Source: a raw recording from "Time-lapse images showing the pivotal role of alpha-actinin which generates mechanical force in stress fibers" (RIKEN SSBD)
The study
The authors use mouse C2C12 myoblasts expressing either an shRNA against all four isoforms of the actin crosslinker alpha-actinin or a non-targeting shRNA. The collection contains confocal time-lapse of stress fibers, FRAP of GFP-actin, and 4-hour phase-contrast movies of sparse cells on fibronectin-coated glass or soft gel.

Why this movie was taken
It is one of several recordings for a single-cell migration assay comparing knockdown and control cells on different substrates. This one shows knockdown cells (a knockdown, not a knockout), seeded sparsely on a 2.3 kPa fibronectin-coated polyacrylamide gel and grown overnight. Grey is phase contrast (Nikon BioStation IM, 37 C, 5% CO2); there is no fluorescence, so stress fibers and alpha-actinin are not labelled. Single panel, 25 frames, 10 min apart, 0 to 240 min; 0.441 µm per pixel, field 353 x 265 µm. No stimulus or drug is recorded. Of 7 focal planes 2 µm apart, one is shown throughout. Contrast is fixed and bright halos can clip; there is no drift or background correction. Whole-field brightness changes are probably instrumental, and stationary blurred rings or shading probably out-of-focus material or optics (both inferred). The recording was not selected for any event.

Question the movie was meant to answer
How do alpha-actinin knockdown myoblasts move and change shape on a soft substrate over 4 hours?

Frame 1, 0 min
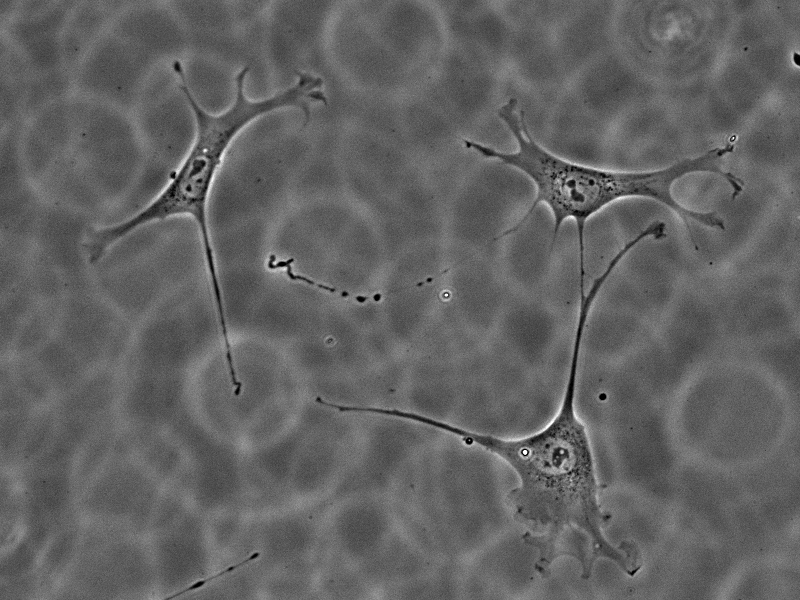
These are mouse myoblasts, muscle precursors that crawl by pushing out actin-driven protrusions, gripping fibronectin through integrin adhesions, and pulling the body and rear forward with myosin. Alpha-actinin normally crosslinks actin filaments, helping to build stress fibers and link them to adhesions, so tension can be held against the substrate. Here its four isoforms are knocked down, not absent, and the 2.3 kPa gel resists pulling far less than glass. The experiment probes how such cells extend, retract and move; without fluorescence, their actin must be inferred from shape.

Three cells are attached and spread after overnight growth, each with a flat nucleus and dark nucleoli. Two are multipolar: concave edges stretch between arms ending in small, ragged tips, which suggests that tension is borne between discrete anchor points. The third looks more polarized, with a broad, ruffled lamella opposite two long, thin processes, probably a front and unretracted tails. One of those processes meets a fine extension from its multipolar neighbour, although phase contrast cannot show whether they adhere. The beaded strand lying between cells is possibly membrane left by a retracted tail. Direction and speed cannot be judged from one frame, and without a control, no trait can yet be assigned to the knockdown.

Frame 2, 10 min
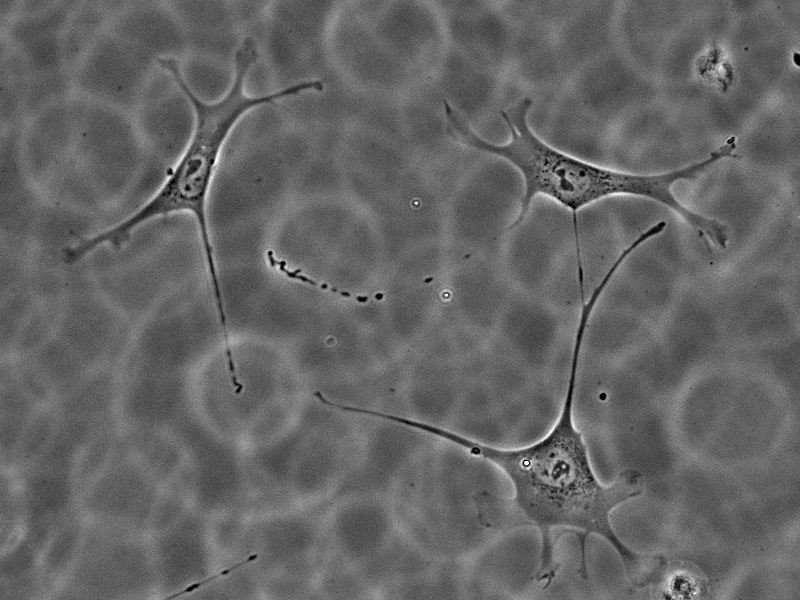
All three myoblasts are remodelling their arms at once, extending some while narrowing or withdrawing others, with little displacement of their nuclei. The left cell lengthens two arms, one by roughly 15 µm, while its forked arm collapses to a thin spike. Its upper neighbour sends out a new broad-based arm and loses the small spikes beneath its body. This is probably local actin assembly competing with myosin-driven retraction as adhesions form and fail.

The polarized cell resolves its lamella into several separate arms joined by concave edges. Its nucleus shifts about 5 µm in that direction, supporting the earlier reading of a front. Both long processes keep their tips nearly in place, so these tails still hold while the body advances.

The upper cell's lower edge is now drawn to a point where the fine strand leaves it, suggesting that the strand carries tension; whether it joins the two cells remains unclear. Without a control, none of this can be credited to the knockdown.

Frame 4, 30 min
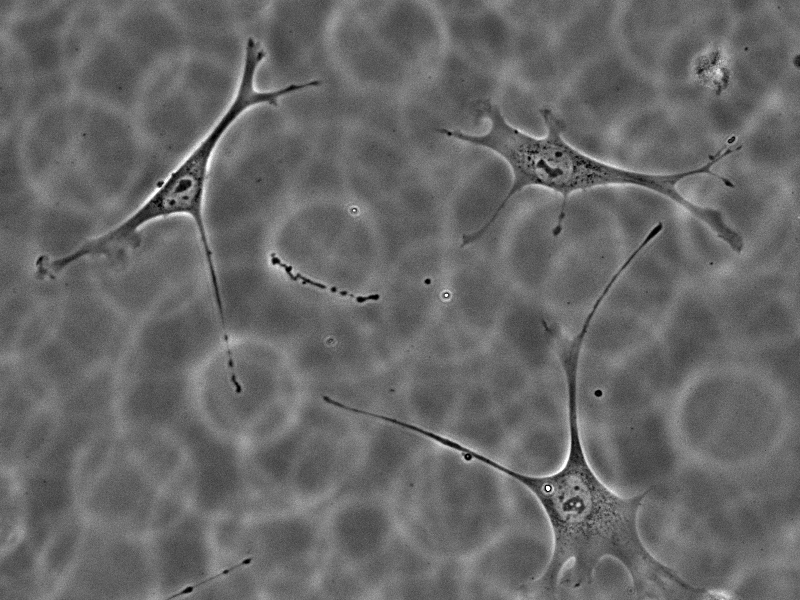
The thin link between the upper and polarized cells is lost by 20 min, and the upper cell's pulled point relaxes into a smooth edge. This supports the earlier idea that the strand carried tension, though breakage and detachment cannot be told apart. The upper cell's nucleus then lies about 11 µm away from its former partner, and a short, knobbed process appears beneath the body by 30 min.

The polarized cell is now clearly migrating: its nucleus advances nearly 20 µm in 20 min while the leading arms broaden and two side arms shrink. Its long tails thin or stretch, one tip holding and the other slipping about 5 µm, so the body moves faster than the rear releases. One tail also sprouts a small lamella, so it is not merely passive; local actin assembly probably persists there.

The left cell withdraws one upper arm and extends the opposite arm by about 14 µm, its nucleus following by about 7 µm, probably an early bias in polarity.

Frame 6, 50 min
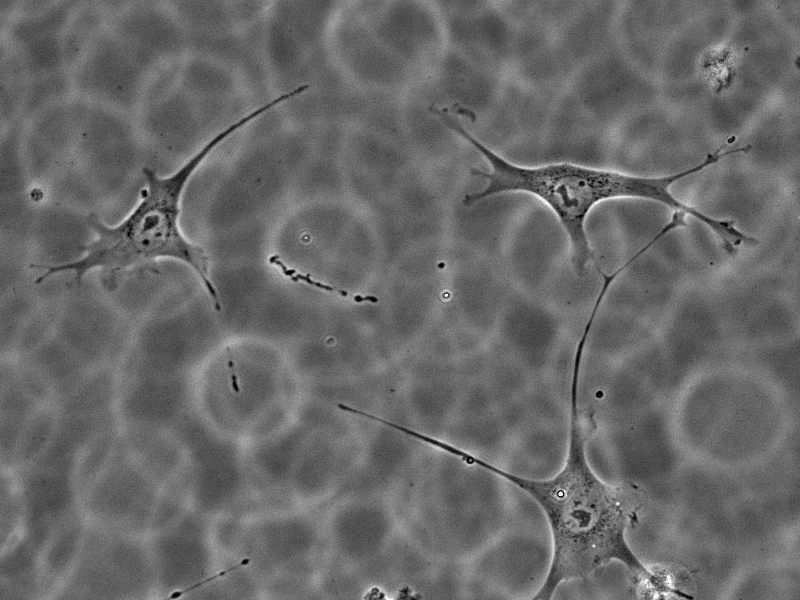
The left myoblast makes a crawling step as its rear yields in stages. Its upper fork collapses to one long tail by 40 min; between 40 and 50 min its tapered lower process draws back, opening a gap of about 17 µm and leaving a beaded length of about 20 µm on the gel, although a thread too fine to see may still cross the gap. The beads support the earlier reading that the old beaded strand is tail membrane. The nucleus moves about 21 µm, half of it before the lower process yields, so that release cannot be the only cause. Ruffled lamellae then spread around the body, probably because released tension lets actin-driven protrusion expand.

The upper cell swaps its slender lower processes for short, broad ones. One lengthens toward its neighbour, and the nucleus follows by about 15 µm, mostly in the last 10 min.

The polarized cell slows to about 7 µm as its leading arms are remodelled and a side lamella ruffles. Its upper "tail" branches and its tip advances about 10 µm, meeting the upper cell's arm, so it is better read as a protrusive arm than an unretracted rear. The other tail still slips inward. Adhesion at the contacts is unproven.

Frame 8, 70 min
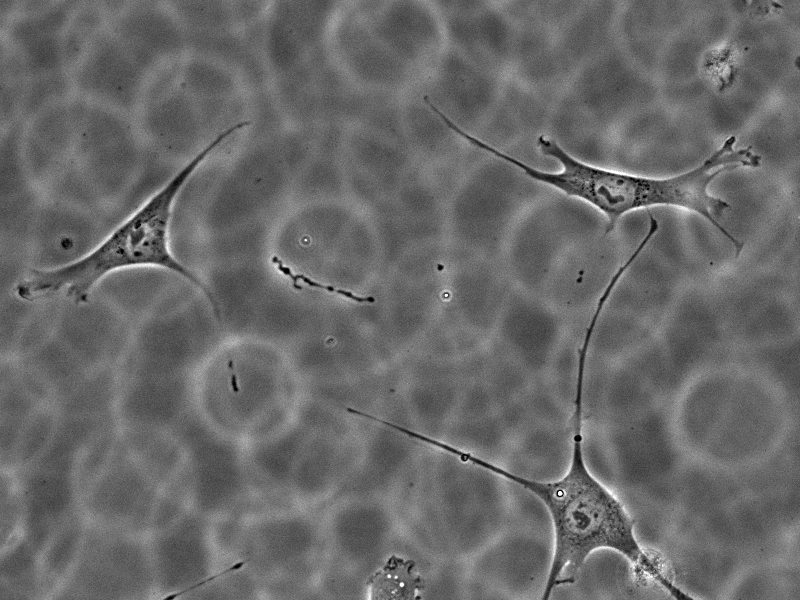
The upper myoblast is crawling by protruding at one end while its opposite arms let go. Its nucleus advances about 20 µm in 20 min, toward a lamella that fills in between the forward arms. Behind it, a forked arm thins to one long tail whose tip stays near its old site, so this adhesion still holds. Its lower arm narrows, then withdraws by 60–70 min, leaving two dark specks near its old tip, possibly membrane remnants.

The left cell loses its side ruffles and concentrates protrusion in one broad, ruffled arm. The opposite arm recoils by over 30 µm within 10 min, then holds, consistent with abrupt adhesion release under tension. Its nucleus moves only about 6 µm, so release alone does not carry the body forward.

The polarized cell stalls: its nucleus barely moves, its side lamella withdraws and one tail slips inward about 5 µm. Its upper arm withdraws about 11 µm even as the upper cell advances, so any contact there was probably weak. A particle that had lain on the gel is picked up by that arm at 60 min and carried about 15 µm toward the body by 70, as beads on lamellipodia are by inward actin flow (PMC5299216). Another myoblast's ruffled front edges in from below, advancing about 15 µm.

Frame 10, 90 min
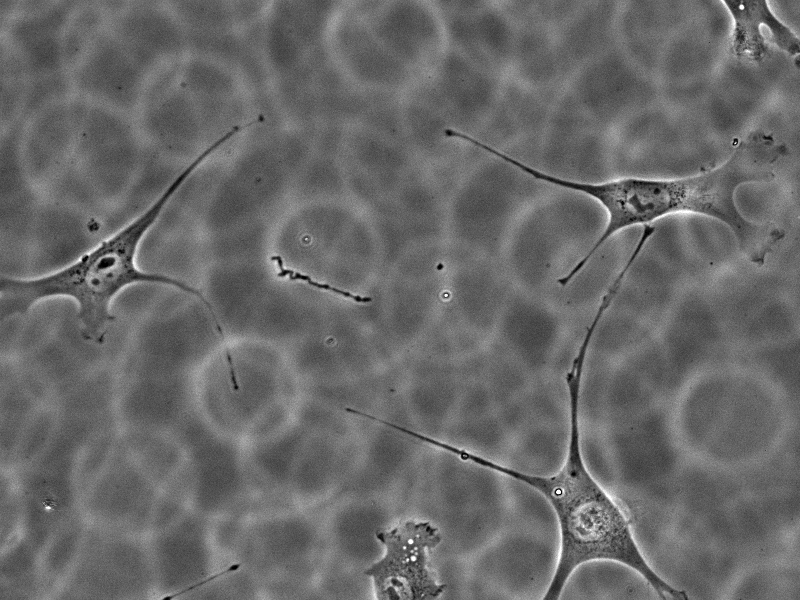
Two myoblasts take another migration step while sending processes back to sites they had recently left. The left cell's nucleus moves about 22 µm as its leading arm splits into two lamellae. Its lower process refills the gap to its beaded remnant by 80 min; the remnant's far tip never moved, so an invisible thread may have linked them throughout. The upper cell's tail slips about 18 µm by 80 min, then holds. Its nucleus advances about 16 µm behind a widening front, and a new lower arm grows nearly 30 µm in 10 min to where the specks marked its lost arm. Both cells are possibly refilling surviving retraction fibers, though chance regrowth cannot be excluded.

The polarized cell remains stalled, its long arms anchored. One arm throws out a sheet at 80 min that is gone by 90, supporting local actin assembly without stable adhesion. The captured particle moves another 15 µm down that arm, and a rounded granular body, probably a dead cell or debris, is carried about 30 µm from a leading arm to above the nucleus. Inward transport on the upper surface from both sides fits continuing actin flow in a cell that is not advancing. The newcomer from below gains another 15 µm behind ruffles.

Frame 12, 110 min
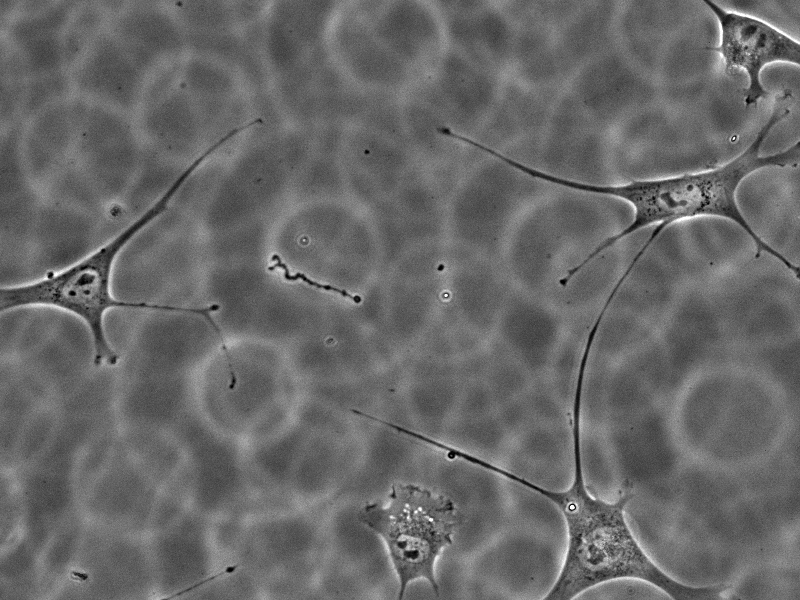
The newcomer from below now displays the classic crawling cycle, front first and body after. Its ruffled front advances about 14 µm by 100 min, then nearly stops while the nucleus keeps moving, about 17 µm overall, and the rear draws into two thin tails. Probably actin pushes the sheet ahead and myosin brings the body up.

The polarized cell ends its stall and resumes its earlier heading, away from its two long processes. The arm opposite them extends about 20 µm, mostly by 100 min, and the nucleus follows by about 13 µm, so its polarity outlasted the pause. Its upper arm lengthens, its tip shifting about 7 µm with the upper cell's moving edge; traction through that contact is possible, but so is independent growth.

The upper cell's nucleus advances about 15 µm while both rear tips hold, so its arms stretch as its front resolves into separate arms. The left cell moves similarly. Its lower process pulls straight to a kink marked by a knob, probably an intermediate adhesion, from which a fine thread runs on to the beaded remnant. The process is therefore held at two points along its length.

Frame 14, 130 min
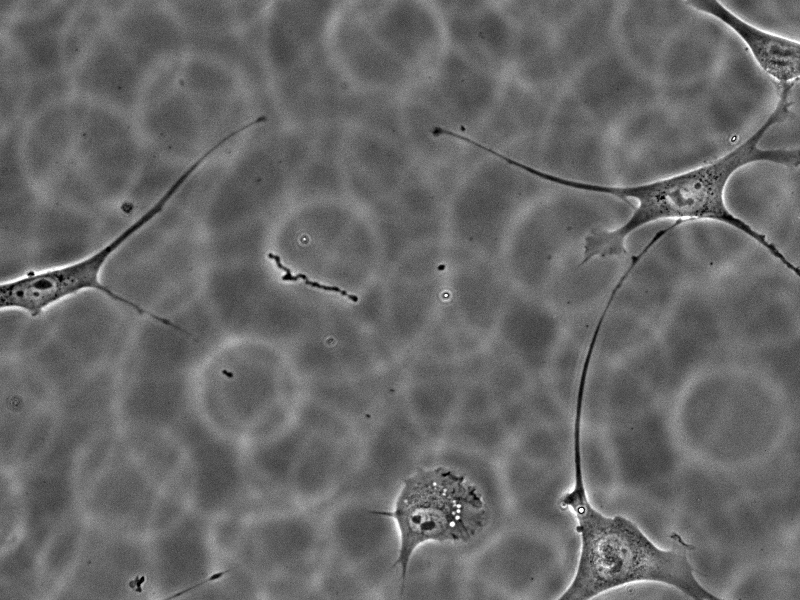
The polarized myoblast abruptly gives up one of its two long anchors. Its leftover tail, about 100 µm long, is still taut at 120 min but gone by 130, leaving a knobbed clump at its base. This is consistent with adhesion failure followed by elastic and myosin-driven recoil, though the nucleus moves only about 6 µm, so other attachments still restrain the body. Its remaining arm advances about 10 µm along the upper cell while that cell's nucleus barely moves, so independent growth now looks likelier than traction.

The upper cell pauses, trading its knob-tipped lower arm for a shorter, fan-shaped lamella, while another myoblast meets its forward arm. The left cell's process springs off its kink by 120 min and straightens toward the beaded remnant, still joined to it by a fine thread. By 130 the remnant has begun to slide, about 4 µm toward the cell, so the far tip is losing its grip. The nucleus moves about 15 µm in those last 10 min, as though a brake were released, yet the long tail holds.

The newcomer turns toward the polarized cell: one wing of its lamella collapses to a spike as ruffles expand on the opposite side.

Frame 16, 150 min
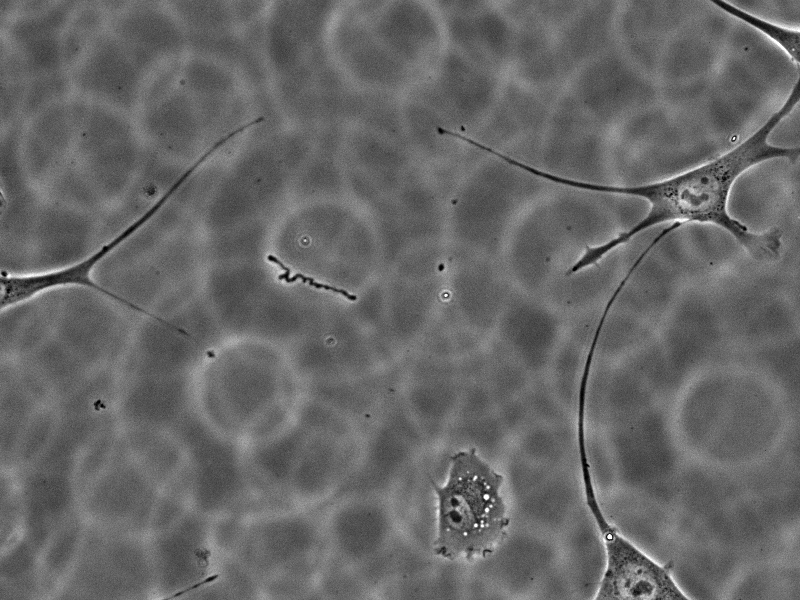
The two myoblasts that have shed anchors are now moving freely, while the others strain against theirs. The polarized cell's nucleus advances about 20 µm, about three times its previous step and on a heading veered away from the lost tail, whose knobbed clump is absorbed. Recoil was therefore quick and body advance followed; losing that anchor probably tipped the balance of forces, and the remaining arm stretches because its far end stays beside the upper cell.

The newcomer pulls in both rear tails by 140 min, briefly becomes a disc ruffling around much of its edge, then turns angular with a smooth, straight rear. Its nucleus moves about 16 µm toward the polarized cell, so contraction and protrusion have probably repolarized it.

The upper cell's nucleus shifts only about 5 µm. Its fan collapses to a spike that thickens again, and its opposite beaded arm withdraws, then sprouts a lamella, suggesting that retraction does not exhaust local actin assembly. The left cell's body crawls out of view. Its long tail stays anchored, but the remnant of its lower process is drawn about 11 µm toward the process tip, so a thread too fine to see probably still pulls on it.

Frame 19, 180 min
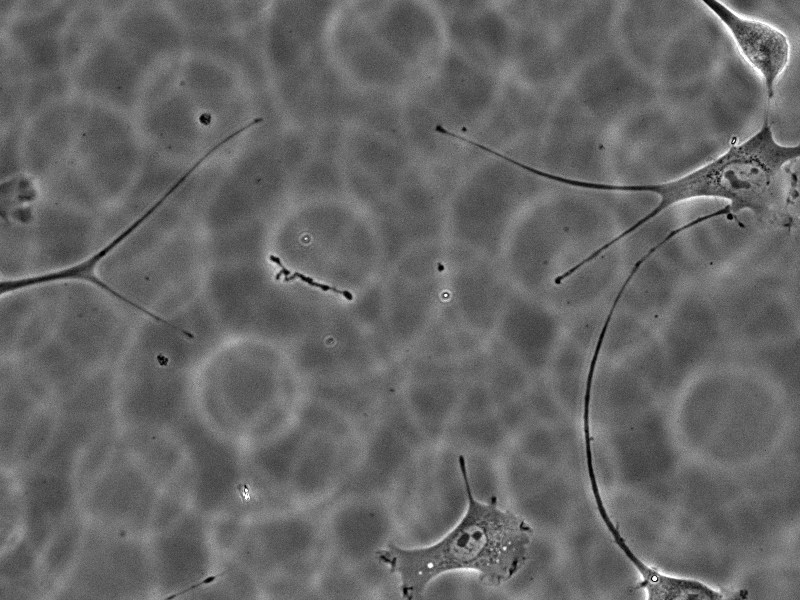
The upper myoblast keeps advancing through contact with a neighbour. Its nucleus moves about 11 µm by 160 min, 7 µm by 170 while the cells press together, then 8 µm as a broad lamella spreads away from the contact, so touching slows it little. The neighbour ends up compact, joined to the upper cell's pointed edge by a thin strand; contact-triggered retraction, tension or early rounding could each explain this. The upper cell's rear tips hold and one rear arm thins to a knobbed thread. Its short forward arm collapses to a spike, then separates from the body and stays joined to the polarized cell's arm.

That arm's visible end advances about 20 µm by 160 min, then stays put as the upper cell's edge lifts away, so it probably grips the gel itself. The polarized nucleus leaves view and the arm lengthens by over 40 µm, staying bowed, perhaps held along its length.

The left cell's remnant has rejoined its process by 160 min, confirming that a thread connected them. The newcomer's polarity toward the polarized cell does not last: it becomes three-armed, spreads another lamella, and its nucleus drifts about 12 µm away from its upper arm, which thins to a spike.

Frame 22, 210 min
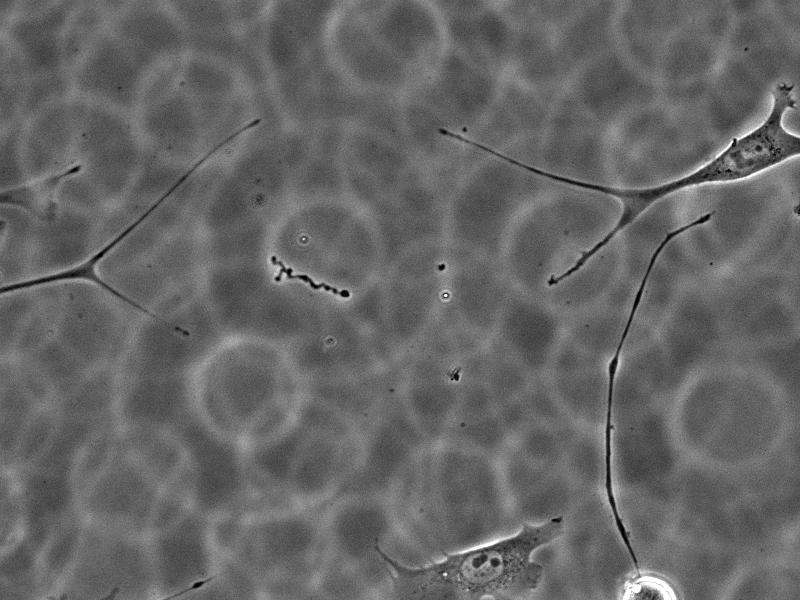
The polarized myoblast rounds up: by 200 min its body at the field edge has thickened, and by 210 it is a refractile ball on its long arm. The arm tip slips about 10 µm and its bow straightens mostly in the last 10 min except for a kink near the tip, supporting the idea that it was held along its length and side attachments let go. The upper cell's neighbour also rounds by 190 min, losing the strand, then leaves view. Both could be entering mitosis or detaching; no division is seen.

The upper cell withdraws its broad lamella by 190 min and raises a new arm on the side that faced the neighbour. Its nucleus advances only about 10 µm; both rear tips hold while their junction thickens, probably as cytoplasm enters.

The newcomer loses its upper arm by 200 min, its nucleus still drifting away (about 15 µm) beneath a taut edge between two arms. Beside the left cell's long tail, another myoblast's forked protrusion reaches about 35 µm into view.

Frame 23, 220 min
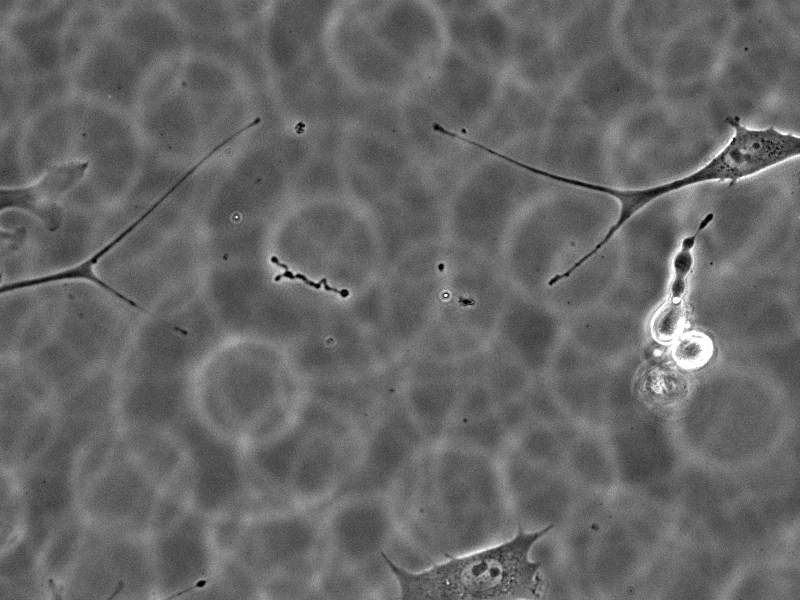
The polarized myoblast recoils along its last anchored arm: its rounded body travels about 110 µm in 10 min toward a tip that barely moves. This fits side attachments failing while the tip grips, with stored tension and probably myosin reeling the body in. The former kink is gone, so that hold failed too, and the arm pearls into beads, as thin processes do when they lose cytoskeletal support. The body is now two smooth, refractile lobes, one drawn out along the arm and one round, with a granular body beside them that is partly out of focus. Rounding followed by two lobes suggests cytokinesis; in a control recording on the same gel, a cell likewise rounded and divided on a beaded, retained arm. Severe blebbing cannot be excluded from one frame. The granular body resembles the debris this cell carried earlier.

The upper cell's nucleus stays put as its newly raised arm gives way to short, ragged spikes; both rear tips hold. The newcomer also barely moves, trimming its ruffled side between taut arms. The left cell's lower process draws back slightly from a fragment that stays at its former tip.

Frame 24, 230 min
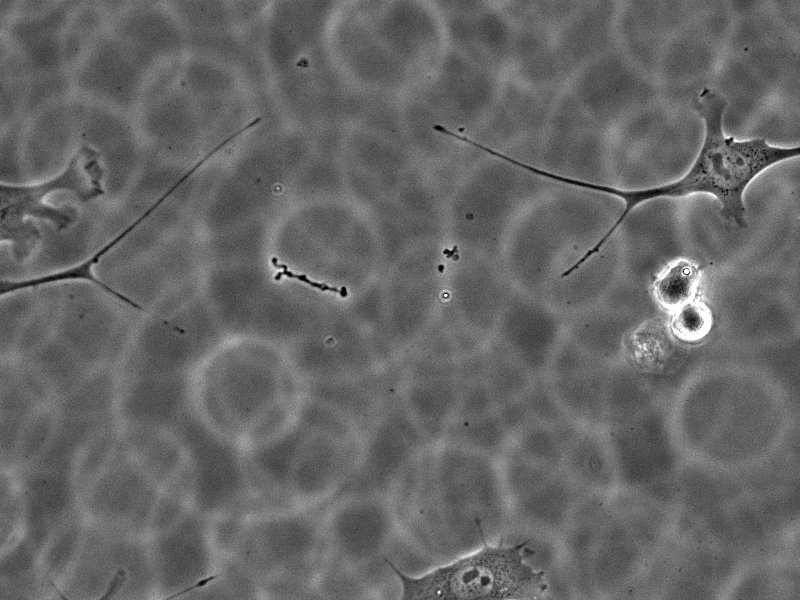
The polarized myoblast loses its last visible anchor and gathers into rounded bodies: its beaded arm disappears into the adjoining lobe as the cluster shifts about 12–15 µm toward the old tip. The two refractile lobes are now similar in size, about 20 µm each, as expected of sister cells just after cleavage, although paired large blebs could still mimic daughters. A small bead carried by this cell since the start sits on the upper lobe, which supports its identity. The granular body keeps its texture and moves with the cluster, so it is probably attached debris or a dead cell rather than a third lobe.

The upper cell reverses: its nucleus moves about 11 µm back toward its rear as two new arms with ragged tips extend about 20 µm to either side and its forward arm narrows. Protrusion is probably redistributing while the front loses traction. One rear tip holds; the other slips about 7 µm and the junction thins, so its earlier thickening was transient.

The newcomer's taut side arm shortens, and its nucleus drifts about 6 µm. A ruffled lamella spreads inward near the left cell's processes, but its owner is uncertain.

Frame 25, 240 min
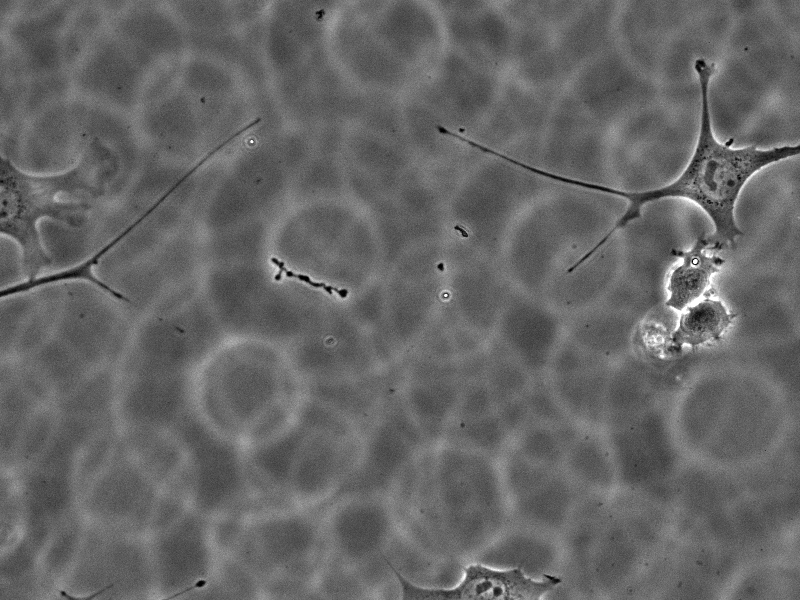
The polarized myoblast now appears to have divided: its two similar lobes flatten, lose much of their bright refractile rim and push out ragged protrusions, as daughters do when they re-form adhesions after mitosis. Paired blebs or a dying cell would not be expected to re-spread this way, although no cleavage furrow was caught. Daughters in other cultures re-spread along retraction fibers over their mother's footprint (PMC7614879); here most of the mother's arms had already gone. The granular body does not spread, so it is probably debris or a dead cell attached to the pair.

The upper cell's two new arms lengthen by about 10–15 µm; one thins to a knobbed tip and the other reaches the nearer daughter's ruffles. Its nucleus moves about 9 µm farther rearward, and a small lamella sprouts at its rear fork, consistent with redistributed protrusion.

The inward-spreading lamella now has a nucleus behind it and extends an arm onto the left cell's process, so it belongs to a separate myoblast. That process shortens, leaving its tip fragment on the gel with no visible link. The newcomer from below is nearly out of view. Without a control in this movie, none of this can be assigned to the knockdown.

